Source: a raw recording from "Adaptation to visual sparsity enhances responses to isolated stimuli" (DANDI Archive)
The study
The authors image genetically targeted neurons of the motion-vision pathways in the optic lobe of living, head-fixed Drosophila by two-photon microscopy while the fly views light and dark patterns. They ask how these neurons adapt to stimulus sparsity, that is, whether contrast changes are rare and isolated or dense.

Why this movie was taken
It is one recording of many, from several flies and cell types, collected to measure visual responses; it was not chosen for what it shows and may be uneventful. Mi1 neurons (ON-pathway medulla cells; R19F01 driver) express jGCaMP7b, brighter with more calcium, in a female 2-7 days old. One optical plane. Top: fluorescence, background-subtracted, fixed contrast. Bottom: difference from each pixel's median in this clip (grey none, white brighter, black dimmer). One minute, starting 2.4 min into a 15 min recording; 195 frames, each averaging 4 raw frames, about 0.31 s apart (13 raw frames/s stated; the file also carries a conflicting rate of 3). Brief signals are blurred by averaging and smoothing. Stimulus identity and times, scale and orientation are not recorded. Speckle is photon noise; paired black and white edges may be tissue motion; faint stripes may be stray stimulus light. Bleaching was not corrected.

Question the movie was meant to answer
Does Mi1 calcium change during visual stimulation, and if so, when, where and in which direction?

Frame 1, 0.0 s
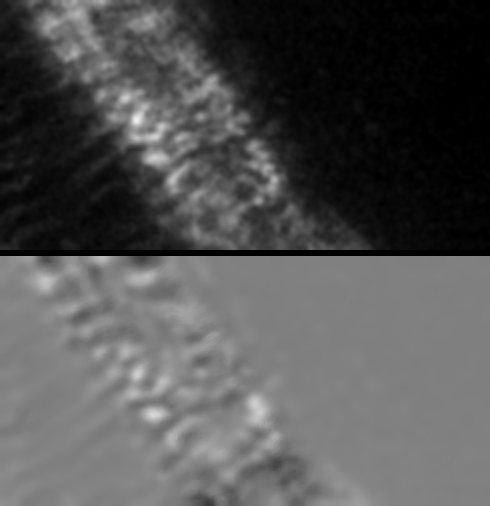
The tissue is a layer of fly medulla neuropil packed with processes of Mi1 neurons, columnar interneurons present roughly once per visual column, so that neighbouring cells report neighbouring points in space. In other work, light onset hyperpolarizes the lamina cell L1. This reduces its inhibitory glutamate release, so Mi1 depolarizes, calcium enters its terminals, and it passes a cholinergic ON signal to the motion-detecting T4 dendrites. Mi1 arbors lie mainly in layers M1, M5 and M9/10. The experiment asks how its responses adapt when contrast changes are rare or dense; jGCaMP7b reports the calcium side of that response.

Here the Mi1 arbors form an oblique band of knotty varicosities, densest along its two margins and sparser between them. Faint, roughly parallel strands beside the band are probably neurites linking this layer to another, though stray light could contribute. Which layer this is cannot be told without a scale or orientation.

The bright varicosities show where indicator and resting calcium are high, not that these cells are responding. The difference view has adjacent light and dark patches all along the band, as expected if the neuropil sits slightly displaced from its median position. Calcium may differ too, but one frame cannot establish an Mi1 response.

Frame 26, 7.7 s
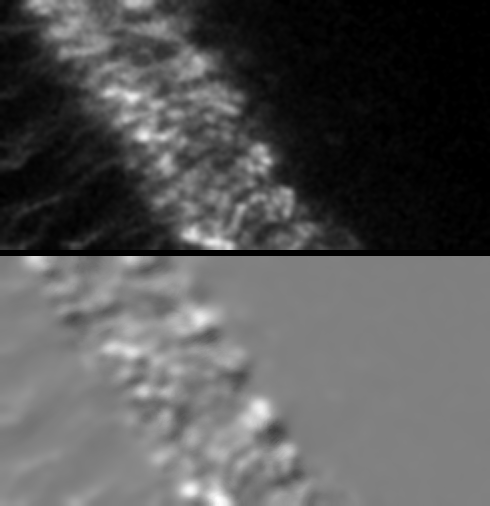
The medulla is moving through the imaging plane, and this movement accounts for most of the local change in the Mi1 arbors, but the layer as a whole also dims and brightens while it lies in one place. The same knots and loops are sharp at 0.3-0.9, 2.2-2.8, 4.3 and 5.5 s. In between, the tissue is smeared or slides briefly to a displaced position, as at 1.5 and 3.4 s, where a bright patch at the cut end of the band leaves the field. In head-fixed flies, muscle contractions and gut or hemolymph pumping commonly push the brain this way; the cause here is unknown.

Because the strands sharpen as branching processes along with the arbors, they are more securely neurites than stray light.

Between 2.2 and 2.8 s, and again between 6.5 and 6.8 s, the arbors stay in register, yet the layer brightens by about a quarter and then dims by about 15%, knots and gaps alike. Displacement cannot do that, so Mi1 calcium is probably fluctuating across many columns together; a small change of depth could contribute.

One far-margin cluster stays above its clip median, which suggests a lasting offset in position.

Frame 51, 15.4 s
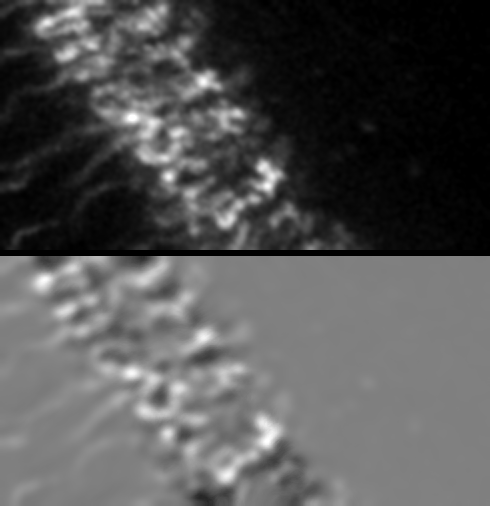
The medulla keeps changing position relative to the imaging plane, and these displacements explain most of the change in the Mi1 arbors, whose shared calcium level shows no lasting rise or fall. From 8.0 to 8.9 s a different depth or place is in view, with an arch of varicosities near the cut end. The earlier pattern is back by 10.5 s, smears at 11.7 s, and returns at 12.0 and 13.5 s. After another smear a displaced pattern holds from 14.5 to 15.4 s: recognizable knots on both margins move the same way, while the bright patch at the cut end leaves the field.

At 10.5 and 13.5 s the same arbors lie in register and differ by only about 3% in brightness. Briefer changes do occur: within the displaced position the layer brightens by about 13% from 14.5 to 14.8 s, knots and neurites alike, which a small shared calcium rise or a slight shift in depth would explain.

By 15.4 s varicosities form loops around unlabelled cores, probably Mi1 branches surrounding other neurons' processes within a column, and strands visibly join the near margin, supporting their identity as Mi1 neurites.

The far-margin cluster travelled with the tissue, so its persistent offset more likely reflected position than a slow calcium change.

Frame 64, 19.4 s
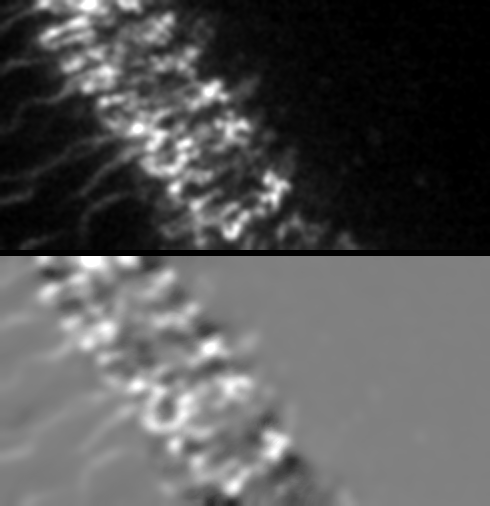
The Mi1 arbors brighten together late in this interval, a probable shared calcium rise superimposed on a medulla that keeps shifting between positions. The arbors smear at 16.0 s, and by 16.6-17.2 s the earlier varicosity pattern is back, with the bright patch at the cut end. From 17.8 s the tissue lies near the displaced position again, and the layer is at its dimmest of the interval at 18.2 s. By 18.5 s its average brightness is up by nearly 30%, although the arbors are then blurred, which would lower their peaks, not raise the mean. At 18.8 s the same loops and knots are sharp and still about 30% brighter than at 18.2 s, and the neurites beside the layer have brightened as much. The gain largely persists at 19.4 s, when the arbors have slid farther the same way.

Compared with 15.4 s, in nearly the same place, the layer at 18.8 s is about 12% brighter, more along the near margin than the far one. Focus cannot explain a gain present in the blurred view, though a brighter depth could add to it. A brightening of all visible columns would suit a light increment, to which Mi1 responds with more calcium in other work (PMC6845231), but no stimulus times are known.

The abrupt, reversible shifts fit the fly's own movements, though the cause is not visible.

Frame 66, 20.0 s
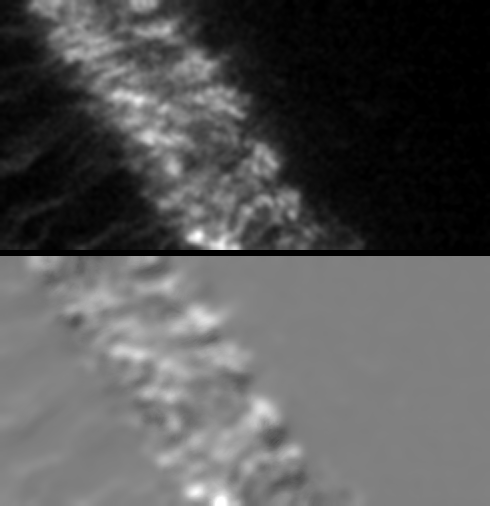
The medulla is swinging back from the displaced position it held at 19.4 s, and the apparent dimming of the Mi1 varicosities reflects this movement rather than a fall in calcium. At 19.7 s the knots and the loop on the near margin remain roughly in place but are drawn out along the layer, so the tissue was probably moving while the raw frames were averaged. By 20.0 s the arbors lie elsewhere, the bright patch at the cut end is back, and the remaining smear runs more across the layer, which suggests motion along more than one direction.

The strands lose definition together with the arbors, as expected from displacement or defocus. Calcium leaving the terminals would dim the varicosities without shifting them or blurring their neurites. The whole trip takes about 0.6 s, fast enough for a muscle-driven movement, though its cause is not visible. With no matched position here, a small Mi1 response can be neither detected nor excluded.

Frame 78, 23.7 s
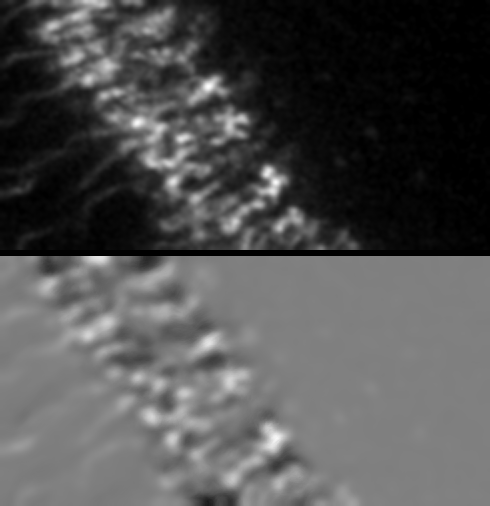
The Mi1 arbors dim together while the medulla lies still, a fall in shared signal that movement does not explain. The tissue is smeared at 20.6 s and then stays in its earlier position from 20.9 to 21.5 s, with the arch of varicosities and the bright patch at the cut end. Over those 0.6 s the same knots keep their places and outlines, but the whole layer loses about 22% of its brightness, near and far margins alike, and the neurites beside it lose about as much or more. That is the pattern expected when calcium falls in many Mi1 cells at once, for instance after a light decrement or as a response fades; a depth change that left every knot in place is less likely.

The layer recovers by 22.8 s, during further smearing, and dims again by 23.4 s. By 23.7 s the arbors have shifted into the displaced pattern, with loops on the near margin and the patch gone.

The 22.5 s smear is informative: motion along the layer blends neighbouring columns yet leaves two denser strata, so Mi1 varicosities are concentrated at two depths across many columns. Strands leave only the near margin. That would suit the terminal M9/10 arbor, where Mi1 contacts T4, but thin cell-body fibres beyond M1 could simply be too dim to see.

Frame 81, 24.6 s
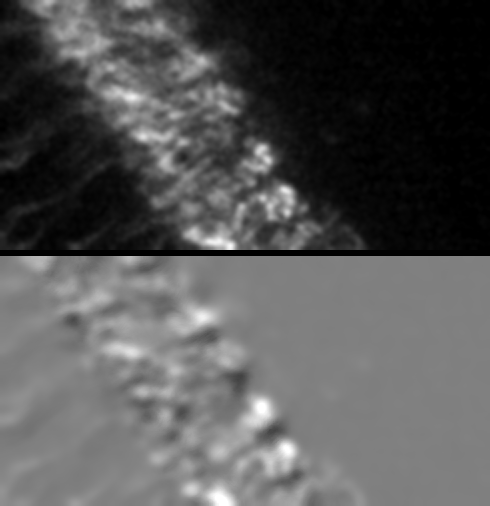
The Mi1 arbors dim slightly while the medulla holds still and then brighten together as it starts to move, so a small shared calcium change is probably riding on the next jump. From 23.7 to 24.0 s the same loops, knots and near-margin strands stay in register and equally sharp, yet the layer loses about 9% of its brightness. At 24.3 s the varicosities smear along the layer in nearly the same place, and the layer is about a fifth brighter. Blur spreads light but does not add it, so either calcium rose across the columns or the tissue passed through a brighter depth. The level holds at 24.6 s.

By then the arbors have shifted, with the bright patch at the cut end back in the field. Two far-margin clusters look strongly brightened, but each has a dark partner where tissue used to lie, which marks displacement rather than calcium entry at those spots. Those clusters are fairly crisp while near-margin branches remain streaked, so the neuropil may be tilting or deforming as well as sliding, bringing different arbor depths into focus. A local Mi1 response could still be hidden there.

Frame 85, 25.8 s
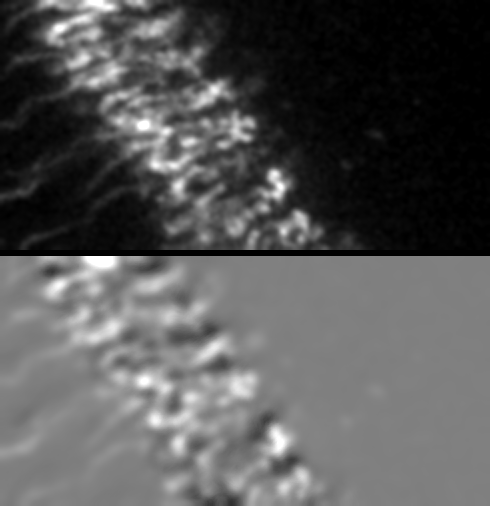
The medulla makes another round trip, and the Mi1 layer brightens modestly during it, before the arbors come into sharp focus. At 24.9-25.2 s the arbors hold nearly still in the earlier position, with the arch of varicosities near the cut end. Matching knots keep similar brightness, so over this brief hold Mi1 calcium shows no obvious rise or fall.

The neuropil then smears along the layer at 25.5 s, and by 25.8 s it sits in the displaced pattern, its loops, knots and neurites all crisp. Sharper focus makes the knots stand out, but the layer's average brightness had already risen by about 12% in the smeared view, so focus is not the whole explanation. A shared calcium rise or a brighter depth would both fit.

The two far-margin clusters from 24.6 s reappear shifted along the layer together with the wedge-shaped knot on the near margin, yet between these times they were fainter or replaced by other branches. The plane is therefore probably alternating between two depths of the arbors, which explains 24.6 s more simply than the tilting I suggested.

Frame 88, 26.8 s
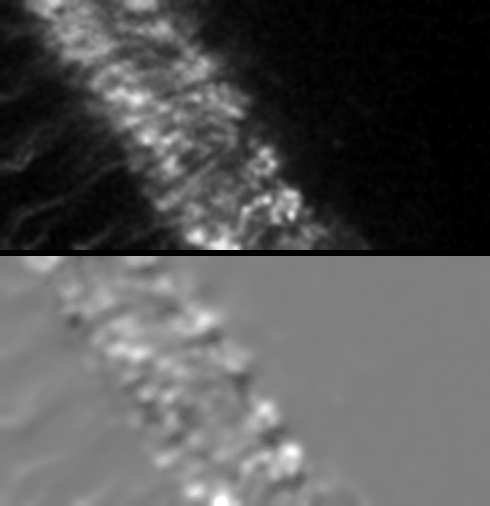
The Mi1 arbors dim slightly during a brief hold, then the medulla swings back to its earlier position. From 25.8 to 26.2 s the loops, brightest knot and far-margin clusters stay nearly in register and at least as sharp, but the layer loses about a tenth of its brightness, so a small shared fall in calcium is more likely than lost focus. The level is the same at 26.5 s.

At 26.5 s the knots midway along the layer remain recognizable, while the pattern near the cut end changes and the neurites look faint and multiplied, probably because more than one position was averaged. By 26.8 s the bright patch and the arch of varicosities are back, which matches a return rather than a local ON response.

Thin, straight streaks now run partway across the layer, roughly parallel to the outside strands. They are probably columnar Mi1 processes linking the two denser strata, though smear may contribute. The band could therefore be M1 and M5, with axons leaving for M9/10, as well as the M9/10 arbor I suggested earlier; the strata alone do not decide.

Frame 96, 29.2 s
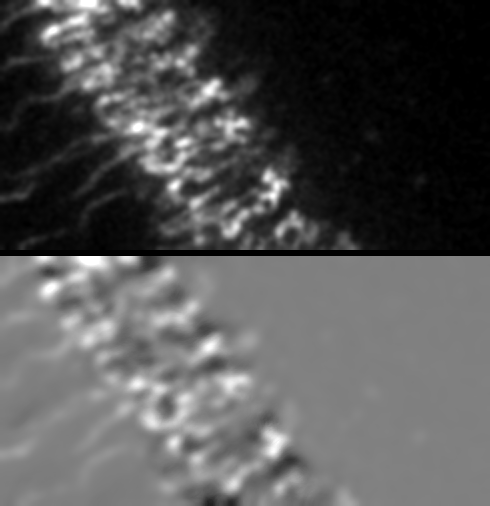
The Mi1 arbors are carried into the displaced position again, and there they brighten together by about a tenth. The earlier pattern still holds at 27.1 s, with the arch of varicosities near the cut end. The tissue then smears across the layer at 27.7 s and along it at 28.0 s, so the medulla probably moves in more than one direction during a single trip. The displaced pattern emerges at 28.3 s and is crisp by 28.9 s.

From 28.9 to 29.2 s the ring on the near margin and the branched far-margin knots stay almost in register while the whole layer brightens by about 11%. The gaps brighten nearly as much as the knots, whereas sharper focus would darken them, so a small shared calcium rise is likely. The neurites outside brighten too, as they would if calcium rose in whole Mi1 cells. The layer was as bright at 28.3 s, so this is a modest fluctuation rather than a new level.

Streaks filled the whole layer during the 27.7 s smear, so my earlier reading of them as columnar processes is weaker; only a few thin cross-strands remain convincing in the sharp tissue.

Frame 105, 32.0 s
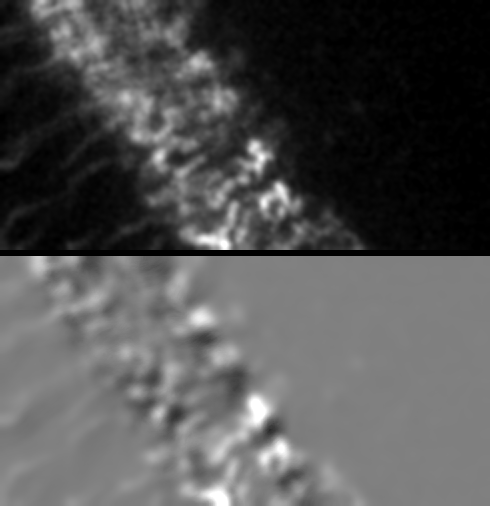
The Mi1 arbors keep much the same calcium level across another round trip of the medulla. The neuropil smears at 29.5 s, sharpens near its earlier position at 30.2 s with the bright patch at the cut end, smears along the layer at 30.8 s, and is back in the displaced position by 31.1-31.4 s. Between 29.2 and 31.4 s the same ring, star-shaped far-margin knot and wedge return in register with similar relative brightness, so no lasting rise or fall is evident, though a transient during the trip could be missed.

By 32.0 s the arbors nearer the cut end have slid along the layer as a group, and the far-margin clusters keep their shapes beside dark partners, which marks displacement rather than local calcium entry. Arbors farther from that end blur, probably from uneven motion or tilt. Because these clusters now share the plane with the bright patch, my explanation at 25.8 s of two alternating depths was too simple; intermediate positions and in-plane sliding also contribute.

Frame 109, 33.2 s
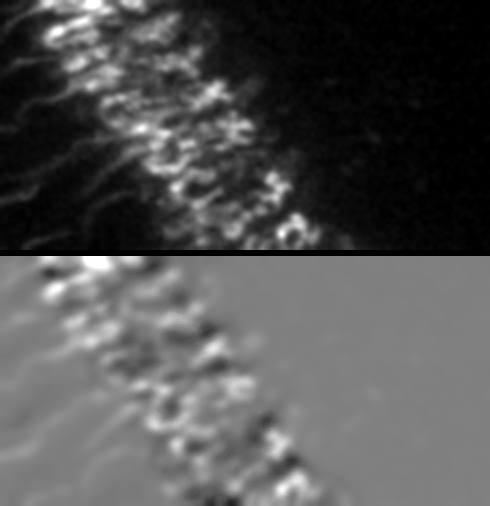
The medulla makes another round trip of about 1.2 s, and the Mi1 layer dims briefly on the way but returns at much the same calcium level. The varicosities smear along the layer at 32.3 s. By 32.6 s the tissue is near its earlier position, with the arch and bright patch by the cut end. There the layer is about 15% dimmer than in the same place at 30.2 s, neurites included, and it recovers by 32.9 s as the displaced pattern re-forms. A short shared fall in calcium would fit; so would a slightly dimmer depth.

Comparing 32.0 with 33.2 s, the near-margin loop, the wedge, the star-shaped knot and both far-margin clusters have all slid by about the same distance toward the cut end, keeping their shapes and spacing. That common shift means much of the motion is rigid sliding within the plane, and it explains why the bright patch has left the field. The two clusters are no brighter after the slide, and the layer as a whole differs by about 1%, so no lasting calcium rise is evident.

Arbors farther from the cut end stand out more at 33.2 s, but they were blurred at 32.0 s, so focus explains that local gain at least as well as a local Mi1 response.

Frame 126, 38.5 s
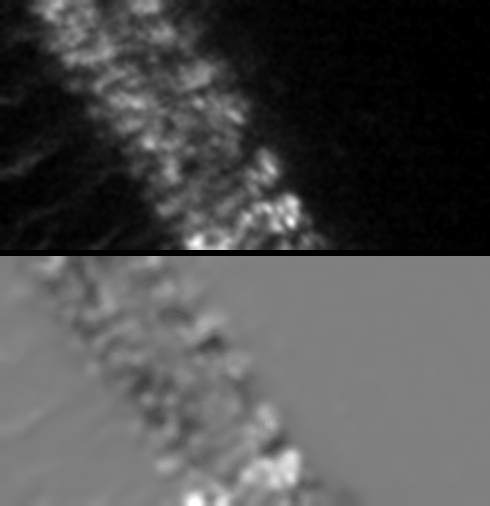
The Mi1 arbors lose about a quarter of their fluorescence together, the largest shared fall so far, while the medulla keeps shuttling between its familiar positions. In the displaced position the layer first brightens by about 20% between 35.1 and 35.4 s, with the ring, wedge and star-shaped knot in place. The tissue smears at 35.7 s and then holds in its earlier position from 36.3 to 36.9 s. During that hold the arch and the other knots stay put, but the whole layer dims by about a fifth, reaching its minimum at 37.2 s.

When the displaced pattern returns at 37.5-37.8 s it is as sharp as at 33.2-35.4 s, yet 23-24% dimmer on both margins, between them and in the outside neurites. A fall seen in place, and found again at a second position, is not displacement or blur. It is too sudden for bleaching. Calcium falling in many Mi1 cells at once explains it best, and in other work Mi1 hyperpolarizes when light decreases (PMC6079023); whether light dimmed here is not recorded.

By 38.5 s the layer has recovered only partly. The arbors and neurites blur while far-margin clusters and the bright patch appear together, probably because a new jump was averaged, so the local brightening there is not evidence of an ON response.

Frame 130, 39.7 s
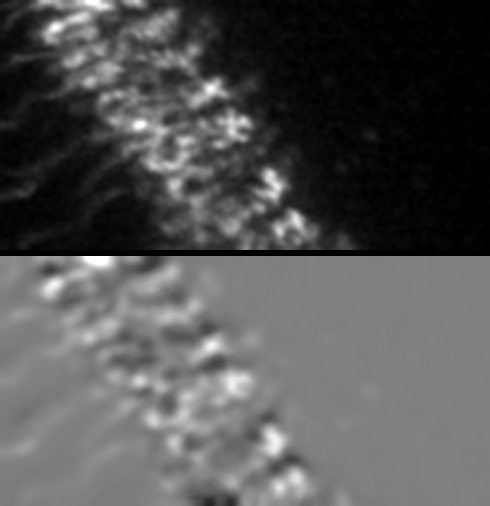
The Mi1 arbors brighten abruptly and together, a strong candidate for a shared calcium rise. From 38.8 to 39.1 s the medulla pauses in its earlier position with the arch and bright patch by the cut end, and brightness stays low and steady, so Mi1 calcium shows no obvious change during that pause. The tissue smears at 39.4 s, and by 39.7 s the ring, wedge, star-shaped knot and neurites are back in the displaced position.

There the layer is about 28% brighter than in the same place at 37.8 s, although slightly less sharp. Both margins, the sparser zone between them and the outside neurites all brighten, the part toward the cut end most. Better focus cannot explain it, and the recovery shows that the fall before 37.2 s was not bleaching. A brighter depth is unlikely because the pattern matches closely. The whole visible stretch of columns rising within about 0.6 s would suit a light increment, but no stimulus times are known.

The far-margin cluster visible beside the arch at 38.5 s has gone by 38.8 s, supporting averaging of two positions. During the pause, thin strands cross the layer beside crisp loops of the arch and persist in both views. That strengthens the case for columnar Mi1 processes linking the two denser strata, which I had weakened at 29.2 s.

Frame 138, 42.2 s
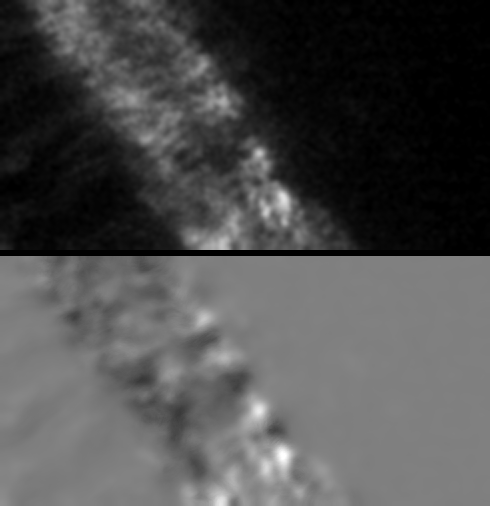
The shared brightening of the Mi1 arbors decays over about a second and a half while the medulla completes another round trip. The arbors smear at 40.0 s, regain their earlier position with the arch and bright patch at 40.6 s, smear again, and are back in the displaced pattern by 41.2 s. There the same ring, wedge, star and clusters lie in register with 39.7 s but are about 22% dimmer on both margins and in the neurites, at equal or better sharpness. Calcium falling back across many Mi1 cells explains this better than depth, because the pattern matches and almost the whole layer dims.

The fall is not smooth: the layer recovers by about 7% at 41.5 s and loses it again by 41.8 s, still in place. Individual varicosities differ around this shared trend, as the more distant far-margin cluster fades and a near-margin loop appears and then loses its outline. Branches do not remodel this fast, so slightly different arbor depths probably enter the plane too.

By 42.2 s the far-margin clusters have slid away from the cut end, much as at 40.0 s, while the neurites fade. Because the clusters shift rather than simply overlap, the mixed view at 38.5 s may be a recurring intermediate position, not only an average of two.

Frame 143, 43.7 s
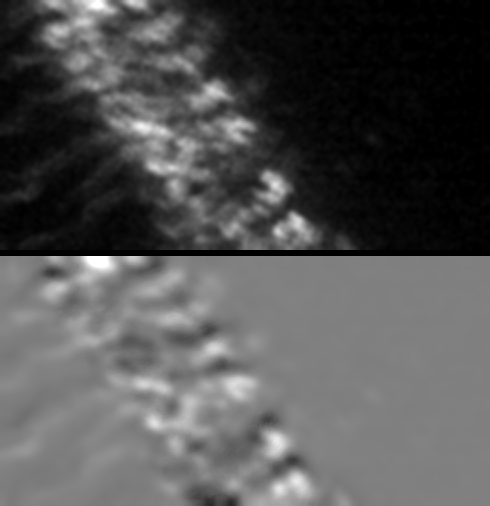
The Mi1 arbors brighten together a second time, four seconds after the rise at 39.7 s, so a shared calcium rise is now the best explanation. The tissue reaches its earlier position by 42.8 s. Through 43.1 s the arch and bright patch by the cut end keep the same low brightness, so Mi1 calcium shows no obvious change there. Thin parallel strands cross the layer beside the arch in both views, further supporting columnar processes linking the two strata.

After a smear at 43.4 s, the displaced pattern is back at 43.7 s, and the layer is about 28% brighter than in that position at 41.8 s. The two far-margin clusters keep their spacing but sit closer to the cut end than at 42.2 s, consistent with in-plane sliding. Many varicosities look drawn out, so blur has moved some of their light into the gaps, but blur alone would leave the average unchanged. Brighter arbor depths could add to the gain. The earlier visit to the displaced position at 41.2-41.8 s was dim, so arriving there does not by itself brighten the arbors.

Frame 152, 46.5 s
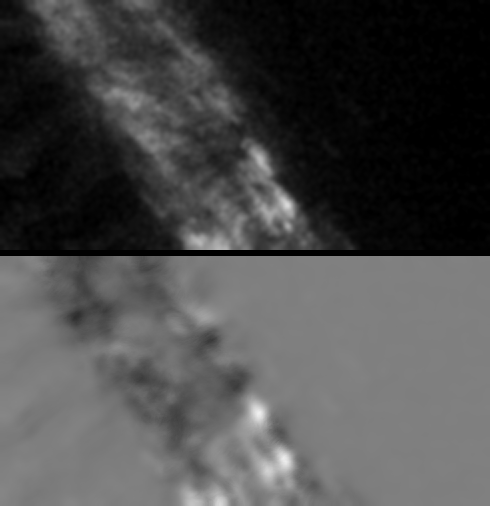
The shared brightening of the Mi1 arbors outlasts a change of position and then decays, which supports a calcium transient over a chance depth. After a smear at 44.3 s the earlier position returns at 44.6-44.9 s, with the arch and bright patch by the cut end. There the layer is about 20% brighter than in the same place at 43.1 s, on both margins and in the neurites, and gains a little more during the pause. Two different positions thus show the same rise, so neither one's depth can be its cause.

The layer then dims. By 45.5 s the displaced pattern is back almost where it lay at 43.7 s, with finer varicosities and darker gaps, but about a fifth dimmer on average. At 46.2 s the far-margin clusters dim in place while a near-margin loop becomes clearer, opposite changes that suit a small depth shift on top of the fall.

At 46.5 s the arbors streak along the layer and the neurites nearly vanish as the bright patch reappears. Motion explains the streaks, but the layer's average is now more than a quarter below its level at 44.9 s, so most columns have also lost signal. The clusters near the cut end stand out partly because of displacement. In other work Mi1 calcium drops when L1 inhibits it (PMC6079023), as after dimming light; the stimulus here is unknown.

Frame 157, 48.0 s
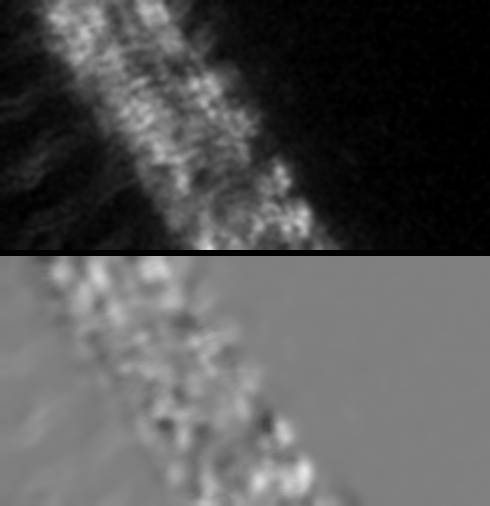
The Mi1 arbors brighten together again, four seconds after the previous rise and this time while the medulla stays close to one position, making this the clearest shared calcium rise so far. After the smear at 46.5 s, the tissue lies near its earlier position from 46.8 to 47.7 s, with the arch and the bright patch by the cut end. Its signal is at the minute's lowest at 47.1 s. By 47.7 s the same knots, shifted only slightly, are nearly 40% brighter averaged over the layer, on both margins and between them, and the neurites outside have gained as much. The arch near the cut end brightens less, by about 20%, so the rise is shared but uneven.

The gain persists at 48.0 s, when renewed smearing blurs the arbors; the similar smear at 46.5 s was dim. Focus is softer at 47.7 than at 47.1 s, so sharpening is not the cause. The gain scales with the labelled arbors, and tissue outside the band stays dark, which argues against stray light. A small shift to a brighter depth could add to it.

The rises at 39.7 and 43.7 s occurred as the displaced position returned, but this one did not, so the brightening does not belong to one position. An ON response is plausible but cannot be named without stimulus times.

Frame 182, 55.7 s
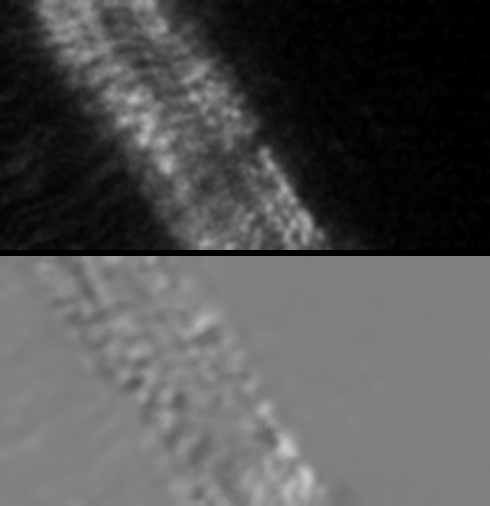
The shared brightening of the Mi1 arbors decays within about a second, and two further rises follow while the medulla keeps shuttling. From 48.0 to 48.6 s the layer loses about 16% of its brightness and then levels off. It jumps again at 49.8 s, up by about a fifth, and by 50.5 s, with the arch sharp in the earlier position, it is about 14% dimmer than in that place at 47.7 s. It stays low until 52.9 s.

At 53.2 s, in the displaced position and in register with the frame before, the whole layer brightens by about 24%. The near-margin ring brightens along its rim and the neurites outside by as much, so sharper focus is not enough to explain it and a shared calcium rise is likely. This gain is gone by 54.2 s. Thin strands cross between the two margins in the sharp view, further supporting columnar Mi1 processes.

Abrupt rises followed by falls lasting about a second suit brief responses reported by an indicator that is slow to release calcium, or light that brightens and dims. At 55.7 s the smeared layer is climbing again. The far margin near the cut end stays bright there, but beside dark partners, which suggests displacement.

